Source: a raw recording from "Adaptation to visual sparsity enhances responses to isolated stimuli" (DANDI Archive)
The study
The authors image genetically targeted motion-pathway neurons in the optic lobe of living, head-fixed flies by two-photon microscopy while the fly views light and dark patterns, to test whether responses depend on stimulus sparsity (contrast changes rare and isolated, or dense). The optic lobe is built of repeating columns serving neighbouring points of the visual field.

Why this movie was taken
It is one of many recordings across cell types and flies, not chosen for what it shows. Tm3 neurons (ON-pathway medulla cells) of a female, 2-7 days old, express GCaMP6f (brighter = more calcium). One optical plane. Top: fluorescence. Bottom: change from each pixel's clip median (grey none, white brighter, black dimmer). One minute, starting 6.2 min into a 15 min recording; 195 frames, each averaging 4 raw frames, about 0.31 s apart (from a stated 13 frames/s; the file also carries a conflicting rate of 3). Background subtracted and smoothed; bleaching not corrected. Speckle is photon noise, paired black and white edges may be tissue motion, faint stripes may be stray stimulus light. Stimulus identity and times, and scale, not recorded; orientation may be rotated or mirrored.

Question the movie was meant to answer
Does calcium in Tm3 neurons change during visual stimulation, where, when and in which direction?

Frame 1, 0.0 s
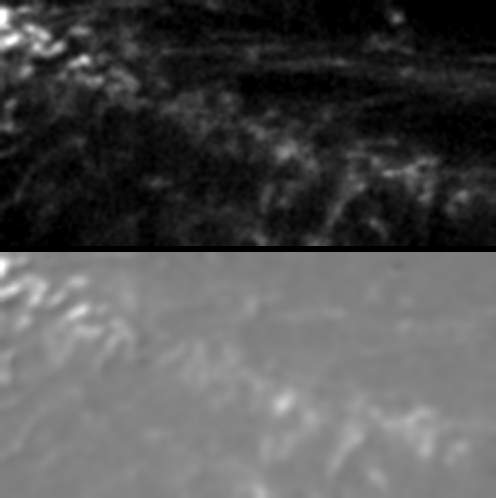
Tm3 neurons carry the ON signal through the fly's medulla. From other work, photoreceptors drive lamina L1 cells, whose glutamate inhibits Tm3 through the chloride channel GluClα. Brightening silences L1, and this disinhibition, with help from a GABA pathway acting through Rdl, lets Tm3 calcium rise (PMC6845231). Each Tm3 pools a few neighbouring columns and sends an axon through the medulla to the lobula, on the way exciting T4 direction-selective dendrites, probably with acetylcholine (PMC5435463). The experiment asks whether this calcium signal depends on how rare or crowded contrast changes are.

In this plane GCaMP6f picks out a diagonal band of knotted arbors and varicosities, probably one or more synaptic layers, with thin fibres running beside it. A dense cluster at one end of the band is brightest, though that partly reflects expression and how much neurite lies in the plane.

The arbors begin in a raised state: calcium signal sits above the clip median in that cluster, in a spot midway along the band and in the branched arbors at the far end, while the faint fibres are close to it. Because the increase follows the neurites with few matching dark edges, tissue motion alone is unlikely. It is probably an ongoing ON response shared across columns, but uncorrected bleaching could make any early frame look high, so later falls and rises must decide.

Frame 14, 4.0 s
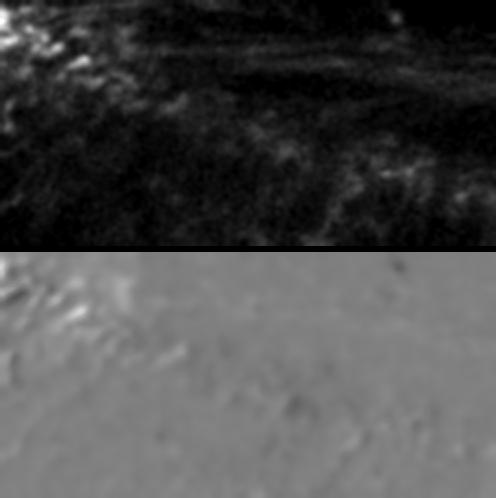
Tm3 calcium in the arbors rises and falls within about a second, and not in unison. The whole band dips for one frame at 0.3 s, the far-end arbors almost to median, and is up again at 0.6 s; the outermost far-end arbors then peak by themselves at 1.2 s. The far end is close to the median by 1.8 s, rises again at 3.4 s and is back near it at 4.0 s. Those rebounds rule out bleaching as the main explanation. At 2.8 s the dense cluster is high while the midway and far arbors are at or slightly below median; at 3.4 s the far arbors are up while part of the cluster is dimmed. My earlier idea of one ON response shared across columns therefore looks too simple: groups of neurites seem to be driven at different times, probably as local brightening reaches different columns, though no stimulus record confirms this.

The quick falls fit calcium clearance plus GCaMP6f decay once L1 inhibition returns. Adjacent light and dark edges in the cluster suggest some tissue shift there, so its dimming is weaker evidence than the far-arbor changes.

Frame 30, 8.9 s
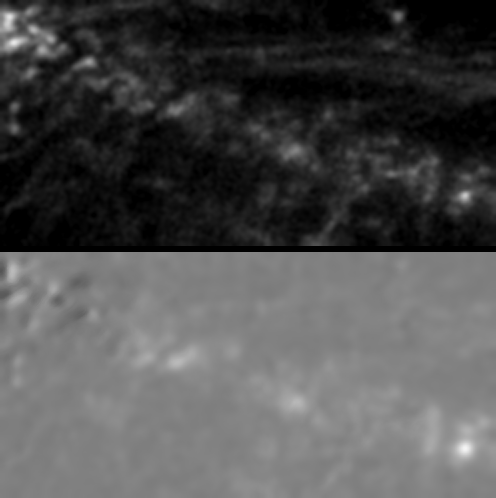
Tm3 calcium now rises in several different sets of arbors in turn, ending with the clearest single-varicosity response so far. The far-end and midway arbors sit at or below the median until 5.5 s and rise modestly with the dense cluster at 6.5 s. At 7.1 s the midway arbors and the stretch reaching back toward the cluster flare without the far end, fade within one frame, and a single midway spot returns at 8.3 s. By 8.9 s the midway arbors, the stretch just beyond the cluster and, most of all, one compact far-end varicosity are high. That varicosity has no dark partner, so calcium entry explains it better than tissue shift.

The cluster brightens broadly at 6.5 and 8.0 s, but shows mixed light and dark patches at 7.4 and 8.9 s. Its broad rises make real calcium change there more convincing, though movement still blurs its falls. Because distant arbors rise sometimes together and sometimes apart, a simple wave along the band does not fit; patchy brightening over several columns probably does. The thin fibres stay near median.

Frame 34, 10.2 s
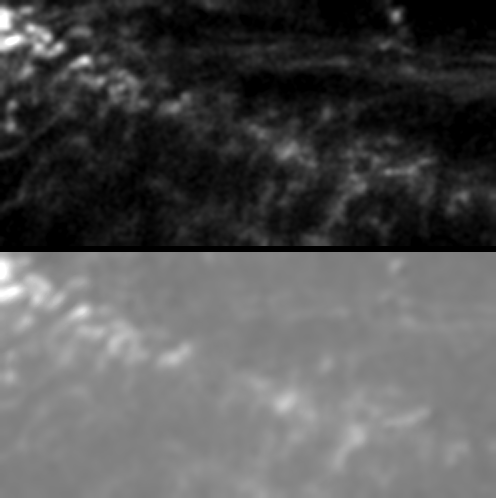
Tm3 calcium now shifts toward the dense-cluster end of the band. The compact far-end varicosity loses most of its signal by 9.2 s, while a new spot rises between the cluster and the midway arbors. By 9.5 s that spot has merged into a broader rise and most of the cluster is up. The cluster's outermost arbors climb last, through 9.8 and 10.2 s, as the region around the spot returns toward median.

Bright input crossing neighbouring columns would probably give this order, but the sweep is incomplete: the midway arbors and the stretch beside the cluster stay raised throughout, and far-end branches rise again at 10.2 s. Several local inputs remain equally plausible.

Few dark partners accompany the cluster's sustained rise, which favours calcium entry. However, arbors sharpen and shift slightly, so focus change may add to it. The varicosity's fall within one frame, fast even for GCaMP6f, may also be partly a shift out of plane, making that response less secure than I said.

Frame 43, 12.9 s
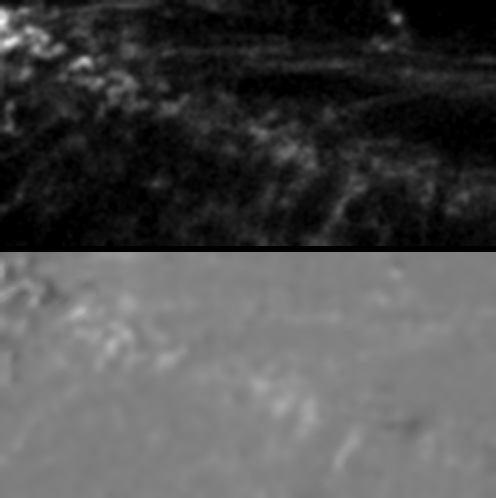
Tm3 calcium stays high at the dense-cluster end while other arbors respond briefly and separately, ending with the midway arbors' largest response so far. The cluster peaks near 10.5 s as the far end drops. By 11.1 s the far-end arbors and a compact varicosity, probably the one seen at 8.9 s, are high while the cluster has weakened, and by 11.7 s most of the far end is back near median. At 12.0 s two varicosities on the cluster's inner side flare, then fade by 12.3 s. At 12.6 s the midway arbors jump within one frame to more than twice their usual signal, with the stretch toward the cluster and the arbors on the cluster's fibre side, and most of that is gone by 12.9 s. The branched far-end arbor rises much less, and the outermost cluster hardly changes. These brief rises fit ON input reaching different columns at different moments, and weaken my single-sweep idea.

The varicosity's apparent return makes its earlier response more believable. The cluster's roughly three-second elevation probably reflects repeated drive, or a lasting focus change. Its drop by 12.9 s leaves mixed light and dark edges, so calcium clearance and tissue shift both remain possible. One slanting far-end branch stays raised throughout while its neighbours rise and fall, perhaps because it has moved into plane.

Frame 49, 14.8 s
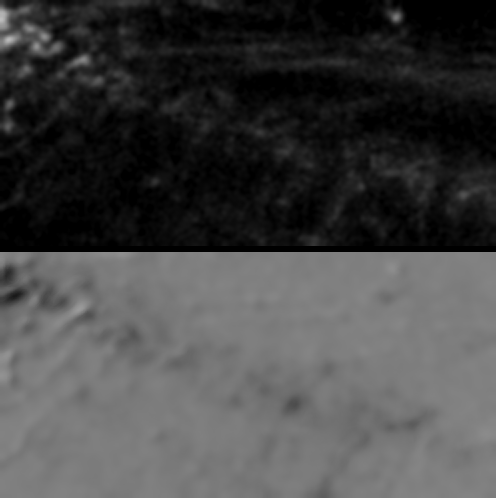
Tm3 calcium rises across nearly the whole band at 13.5 s, then falls to the lowest level seen so far. The midway and far-end arbors climb together within one frame, including a compact far-end varicosity. Most of the far end drops by 13.8 s, while the midway arbors fade more slowly. Varicosities on the cluster's inner side flare at 14.2 s, when the rest is already declining. A broad brightening followed by a local one would probably give this pattern, so shared drive and column-by-column drive both seem to occur.

By 14.8 s arbors all along the band are below median while the thin fibres stay near it, which argues against a general signal loss. Renewed L1 inhibition probably lets calcium clear. Because the median includes many responses, this may be resting calcium rather than active suppression. Striped light and dark edges in the cluster still suggest tissue shift. The slanting branch also rises and falls here, weakening my idea that it had merely moved into plane.

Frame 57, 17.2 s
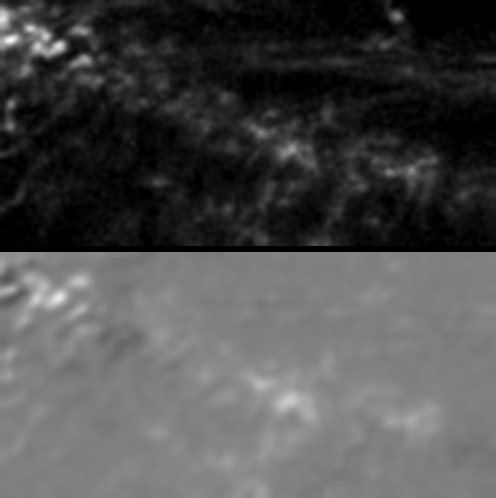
Tm3 calcium stays low for about two seconds, then jumps in several separated arbor groups at once. From 15.1 to 16.3 s the band stays below median, with the dense cluster lowest near 15.1 to 15.7 s and the midway arbors levelling off rather than falling further. This plateau fits resting calcium under L1 inhibition, though continued active suppression would look the same.

The cluster partly recovers by 16.9 s with striped light and dark edges, and a thin process near it and a fibre on the opposite side of the band brighten briefly, so some tissue shift probably occurs here. By 17.2 s, most of the cluster, the midway arbors and a far-end branch are well above median. The midway rise has no dark partner, so calcium entry explains it better than movement. Its near-simultaneous onset suggests brightening shared by distant columns, as at 13.5 s. A patch just beyond the cluster stays low, so the drive is not uniform, unless that patch has left the plane.

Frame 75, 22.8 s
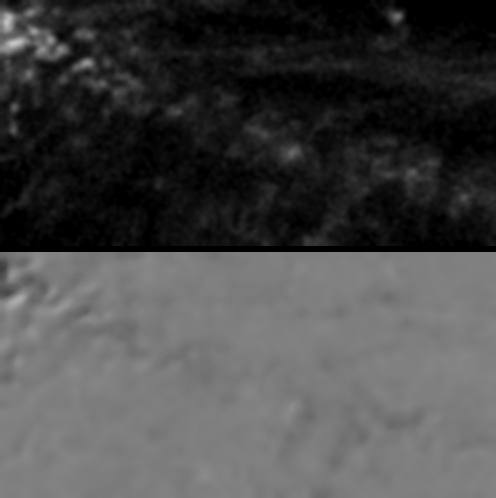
Tm3 calcium goes through repeated rises separated by short falls, and the far end gives its strongest response so far by itself. By 18.2 s almost the whole band is raised: the far-end arbors climb further while the midway arbors already weaken. The patch beyond the cluster, low at 17.2 s, has risen too, so it had not left the plane for good.

The cluster is near median at 19.1 s. At 19.4 s the branched far-end arbor and its slanting branch flare together, to about twice the arbor's usual signal, stay high at 19.7 s and have mostly drained by 20.0 s, when the cluster is partly below median. The midway arbors rise little and the flare has no dark partner, so calcium entry through ON drive confined to a few columns is the best explanation. The branched arbor rises again at 20.6 s with the stretch just beyond the cluster; the cluster and midway arbors rise by 21.5 s, and the outermost far-end varicosity by 21.8 s, while the patch dims once more.

By 22.8 s most arbors are at or below median, consistent with renewed L1 inhibition and calcium clearance. Striped edges in the cluster and a light-dark pair midway indicate some tissue shift, but movement alone cannot explain the broad, largely unpaired rises.

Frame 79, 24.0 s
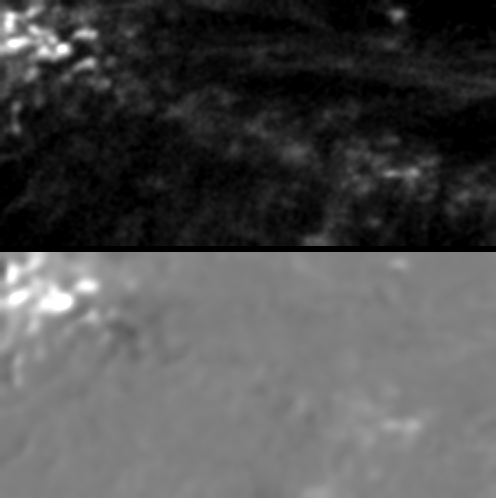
Tm3 calcium stays low along most of the band for about a second, then jumps in the dense cluster within one frame. The far-end arbors have already risen modestly at 23.1 s and stay slightly raised, while the midway arbors sit at or just below median. From 23.1 to 23.7 s the cluster keeps nearly the same light and dark stripes and the fibres are displaced in the same direction, so the stripes mainly reflect a held tissue displacement rather than local calcium changes.

At 24.0 s several cluster varicosities flare together as the far-end arbors strengthen again. The flare has few dark partners and is much larger than the earlier edges, so calcium entry after release from L1 inhibition probably dominates. The tissue has moved only partly back, and a sideways shift cannot raise the summed signal of the whole cluster this much, though a focus change may add to it. The patch beyond the cluster stays dim and the midway arbors only return to near median, which fits ON drive reaching selected columns rather than the whole band.

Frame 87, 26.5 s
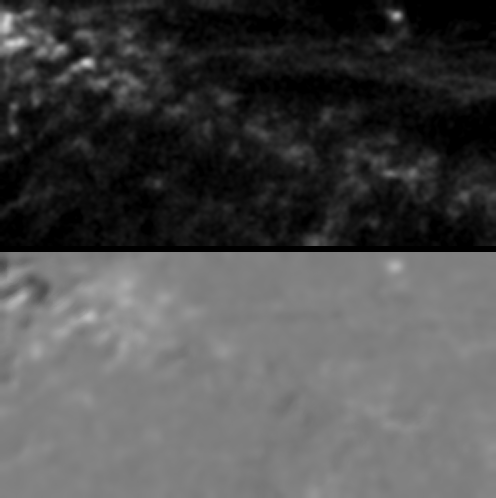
Tm3 calcium drains from the dense cluster over about a second, then rises in the neighbouring arbors that had stayed low. The flare is still strong at 24.3 s, much weaker by 24.9 s and gone by 25.2 s. This graded fall fits calcium clearance and GCaMP6f decay, and makes a momentary focus jump a less likely cause of the flare.

The far-end arbors follow a different course: they dip at 24.3 s, recover, rise most broadly at 25.5 s alongside a smaller cluster rebound, then shrink to one compact varicosity before nearing median at 26.5 s. The two ends therefore probably receive some shared ON drive as well as separate local input.

At 26.5 s the cluster's inner side and the patch beyond it, dim at 26.2 s, rise diffusely with few dark partners, suggesting calcium entry in newly driven columns. The outermost cluster shows paired light and dark bands from 26.2 s, so tissue shift probably dominates there and may contribute to the neighbouring rise.

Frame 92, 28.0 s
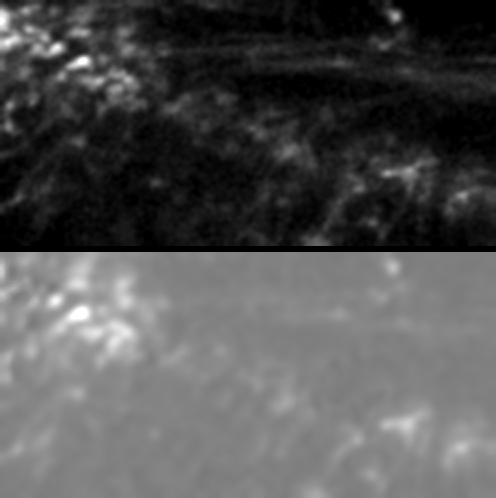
Tm3 calcium rises along the band in stages and ends with strong responses at both ends. The diffuse inner-cluster rise at 26.5 s has lost about half its excess by 26.8 s, a fast but possible fall for this indicator, so those columns were probably driven only briefly. From 27.1 s the outermost cluster varicosities rise while the far-end arbors sit slightly below median. The stretch between cluster and midway arbors builds from one spot at 27.1 s to a broad elevation reaching the midway arbors by 27.7 s.

At 28.0 s the cluster's inner varicosities and several far-end arbors flare together, while the stretch between them weakens. These opposite changes argue against a uniform focus shift and fit release from L1 inhibition in separate column groups, probably as brightening reaches both at once. Still, a slanting process near the cluster sharpens from 27.4 s, the thin fibres brighten slightly at 28.0 s and the tissue shifts sideways over this interval, so some movement into plane may add to the flare.

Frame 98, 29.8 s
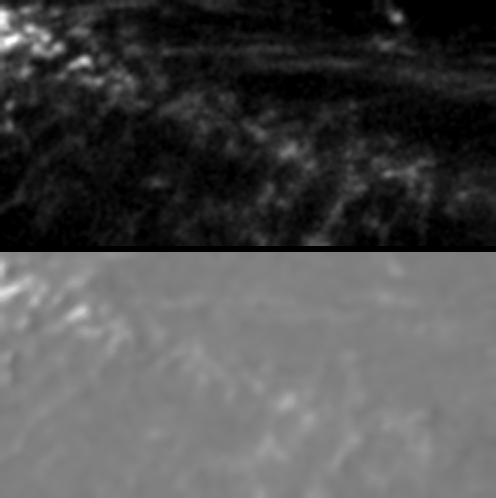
Tm3 calcium stays high in the dense cluster's inner varicosities for about 1.5 seconds, then falls there as the middle of the band rises. The cluster dips at 28.3 s, rebounds at 28.6 s and then declines, so repeated ON drive probably prolongs its response. The branched far-end arbor weakens during that rebound and recovers at 28.9 s as the cluster declines. This exchange again points to separate column input rather than one shared drive.

The midway arbors drop slightly below median by 28.3 s and recover at 29.2 s, while the stretch beside the cluster dips until 29.5 s. By 29.8 s that stretch and the midway arbors are raised with few dark partners, which fits calcium entry after local release from L1 inhibition. Meanwhile the inner cluster loses most of its excess signal, probably through calcium clearance. However, the thin fibres stay slightly raised through much of the plateau, and the outermost cluster keeps streaked edges, so a held tissue shift may have contributed to the cluster's long elevation.

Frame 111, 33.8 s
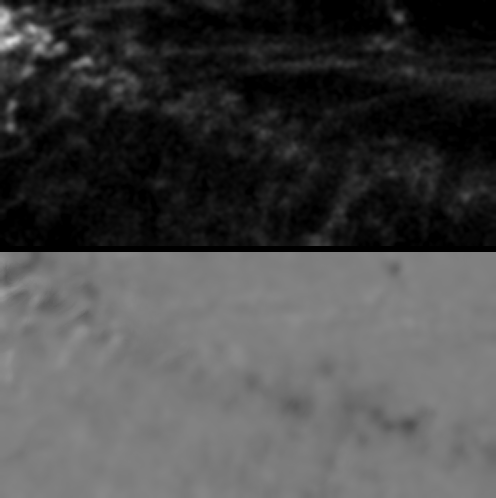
Tm3 calcium passes through a staggered set of responses, then falls below median along most of the band. The far-end arbors rise broadly at 30.5 s, and by 30.8 s the cluster, midway and far-end arbors are all high, so the inner cluster's decline at 29.8 s was only a pause. The far-end response narrows to the branched arbor and slanting branch at 31.1 s, and nearly the whole band is back near median at 31.4 s. From 31.7 to 32.0 s the inner cluster, the stretch beyond it and the midway arbors rise again without the branched far-end arbor, which stays near median.

The midway arbors drop by 32.6 s, rebound at 32.9 to 33.2 s and are below median by 33.8 s, without matching dark edges at their peaks. Repeated release from L1 inhibition probably drives them, separately from their neighbours. The outermost cluster is raised again until 33.2 s beside dark patches, so displacement may contribute there. At 33.8 s the fibres remain near median, favouring calcium clearance over general signal loss, although an isolated spot beyond them also dims, so a small focus shift remains possible.

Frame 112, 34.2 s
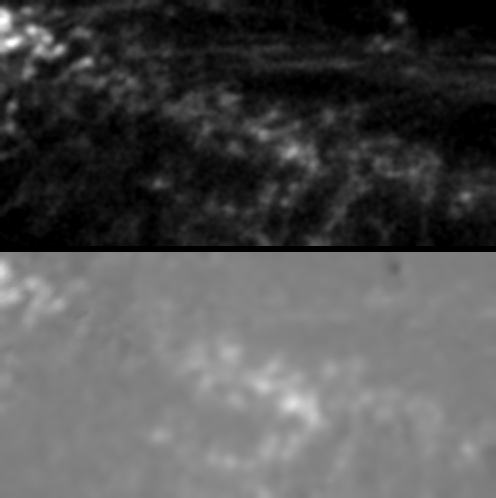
Tm3 calcium jumps along most of the band within one frame, about 0.3 s, with the strongest rise in the midway arbors, which go from about two thirds of their usual signal to nearly twice it. The stretch reaching back toward the cluster rises with them, and the dense cluster's outer varicosities flare at the same time, while the far-end arbors climb only modestly. The cluster's inner varicosities, between these two groups, stay close to median. This fits a broad brightening that releases many columns from L1 inhibition together but drives them unequally, as at 13.5 and 17.2 s.

Small varicosities and short branches on the side of the band away from the fibres also light up, perhaps arbors of the same columns in another layer.

The midway rise has no dark partner and the fibres change far less, so calcium entry probably dominates. The isolated spot beyond the fibres remains dim as the band recovers, which weakens my suggestion that a focus shift explained both dimming together.

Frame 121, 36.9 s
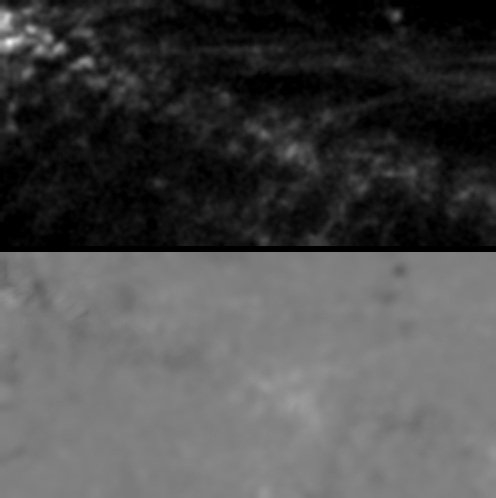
Tm3 calcium falls quickly, rises again along the whole band for over a second, then returns to near resting level. By 34.5 s the midway arbors have lost much of their flare, while the patch beyond the cluster and the branched far-end arbors dip below median. All are raised by 35.1 s, the far-end arbors most strongly, with few dark partners, so another shared release from L1 inhibition probably drives calcium entry.

The columns then diverge: the far end weakens as the dense cluster peaks at 35.7 s. At 36.0 s the outermost cluster dims while a varicosity on its inner side and the stretch toward the midway arbors stay high. The far-end arbors outlast most others at 36.3 s, suggesting added local drive.

The short branches away from the fibres rise and fade roughly with the midway arbors, supporting shared columns. By 36.9 s only the midway arbors remain slightly raised, consistent with calcium clearance; streaks in the cluster from 36.3 s probably reflect tissue shift.

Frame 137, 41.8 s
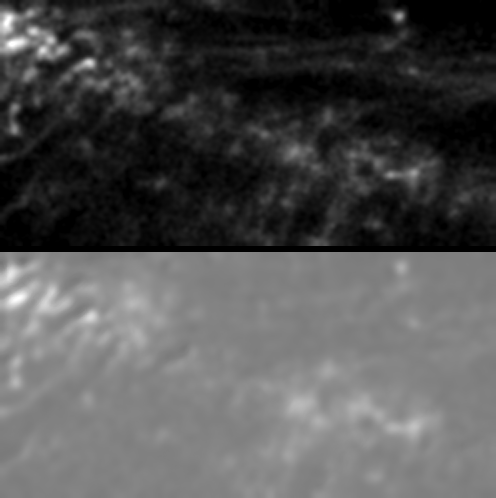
Tm3 calcium stays low at first, passes through small staggered local rises, then builds at both ends of the band. At 37.2 s the cluster and far-end arbors are below median, the far end stays low at 37.8 s, consistent with renewed L1 inhibition, and it recovers by 38.5 s. The stretch from the dense cluster to the midway arbors rises modestly at 39.4 s. By 40.3 s the rise is confined mainly to the patch beyond the cluster and a far-end spot; at 40.6 s the midway arbors flare for one frame, with the cluster's fibre side, probably as ON drive reaches different columns. The cluster's strong light and dark stripes at 39.4 and 40.3 s point to tissue shift, since cluster, midway arbors and fibres are displaced the same way.

The cluster's fibre side stays high at 40.9 s while the far end dips again. Both ends then climb over about 0.6 s, and by 41.8 s the cluster, midway and far-end arbors are all high, but the stretch between them stays near median. Broad release from L1 inhibition probably drives this unequally. Slanting processes near the cluster sharpen and the isolated spot beyond the fibres brightens, so movement into plane may add to it, especially in the cluster; the largely unpaired midway and far-end rises better support calcium entry.

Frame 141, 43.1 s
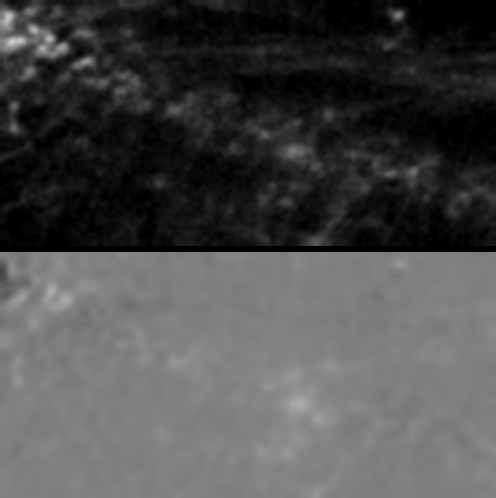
Tm3 calcium drains from the band at different rates after the shared rise, lasting longest in the midway arbors. The patch just beyond the dense cluster fades smoothly to near median by 42.8 s, and the far-end arbors shrink to one branch before nearing median at 43.1 s, as expected from calcium clearance once L1 inhibition returns. The midway arbors instead strengthen slightly, peak near 42.5 s with the short branches beside them, and remain raised at 43.1 s. One indicator reports all these arbors, so those columns probably received later or repeated ON drive.

The cluster is harder to read. Within one frame its flare weakens, dark stripes appear and the slanting processes fade, so movement into plane probably did add to the 41.8 s flare. Its inner varicosities rebound at 42.8 s, but the outermost part darkens beside them at 43.1 s, leaving tissue shift and calcium change mixed. The midway and far-end declines lack such paired edges, making them the better evidence.

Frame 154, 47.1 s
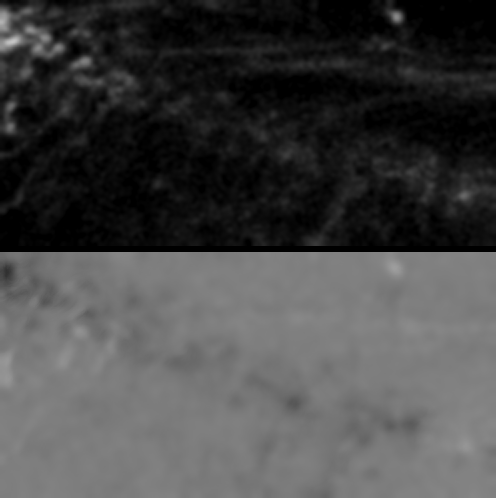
Tm3 calcium rises weakly along the whole band, then strongly at the far end and in the dense cluster at different times, before falling below median. The shared rise at 43.7 s is gone by 44.3 s. At 44.6 s the branched far-end arbor and one spot beyond the cluster rise together; by 44.9 s only the far end is still high, without dark partners, while the midway arbors sit slightly low: good evidence for ON drive confined to a few columns.

By 45.5 s nearly the whole band is raised, and at 46.2 s the cluster flares while the far end is weakening, with its inner varicosities still high at 46.5 s when the far end is back near median. Brightening travelling toward the cluster could give this order, but the broad intermediate rise fits separate shared and local inputs equally well.

At 47.1 s the midway and most far-end arbors are low, consistent with renewed L1 inhibition and calcium clearance; one far-end varicosity stays slightly raised. The fibres, raised a second earlier, are only back at their median. The isolated spot remains bright and the cluster is slightly displaced, so a small focus shift may deepen the fall, particularly in the streaked cluster.

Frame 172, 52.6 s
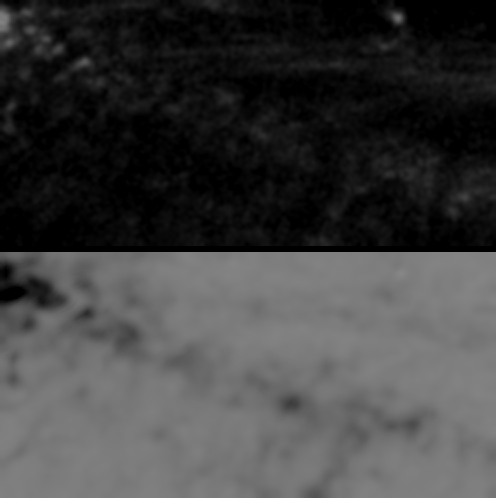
Tm3 calcium settles into the longest low state so far, broken by brief responses in a few columns and one weak rise along most of the band. By 47.4 s the dense cluster is well below median, and most arbors then hold at about 40 to 50% of their earlier usual signal. The light and dark stripes mostly vanish as the cluster falls further, so the focus shift I invoked at 47.1 s is not needed to explain the low state.

The neurons are still responsive. The outermost cluster varicosity doubles at 49.5 s, and a curved far-end process flares at 49.8 s and again at 50.5 s without a dark partner. At 51.1 s the inner cluster, midway and branched far-end arbors all partly recover, the last nearly to median. A weaker spot rises beyond the cluster at 51.4 to 51.7 s, and all are down again by 52.6 s. This probably means most columns rest near baseline under L1 inhibition while occasional brightening, mostly local but once shared, releases some. A sparse stimulus would fit, but its identity is unknown. The fibres also dim, by about a fifth, so a small focus or stray-signal contribution remains possible, but the arbors lose more than twice that fraction.

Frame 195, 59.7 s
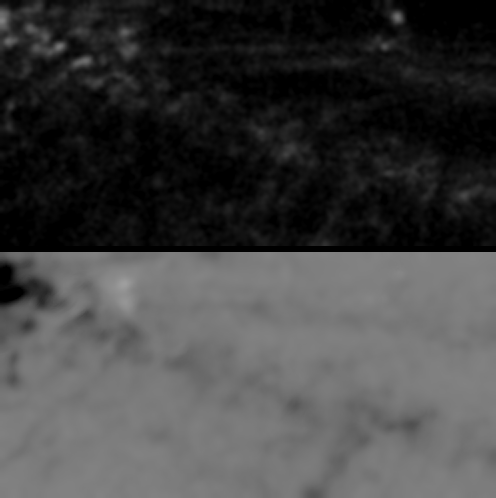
Tm3 calcium stays near its floor for most of another seven seconds, so the low state that began by 48.0 s now spans about twelve, though brief responses keep breaking it. Between them the dense cluster, midway arbors and far-end branches hold nearly the same below-median pattern, at roughly 35 to 45% of their usual signal before the fall. The abrupt start and long plateau fit most columns at rest under L1 inhibition, probably during a sparse stimulus or a pause, better than gradual bleaching. The fibres are lower too, by about a third, so slow bleaching, focus drift or stray signal probably deepens the fall without explaining all of it.

Small groups of columns still respond. At 53.5 s the branched far-end arbor, its outer neighbours and a patch beyond the cluster rise within one frame, the far end above median, and most of this is gone by 53.8 s. From 56.3 to 56.6 s the outermost cluster varicosity flares above median and fades over the next second. Arbors on the cluster's fibre side rise briefly at 54.5 and 55.4 s, and at 59.7 s a pair of varicosities there rises without a dark partner, as the midway arbors recover slightly. Local release from L1 inhibition probably drives calcium entry each time. The isolated spot beyond the fibres dims and returns, and a slanting process shows a light-dark pair at 55.1 s, so small tissue shifts continue.

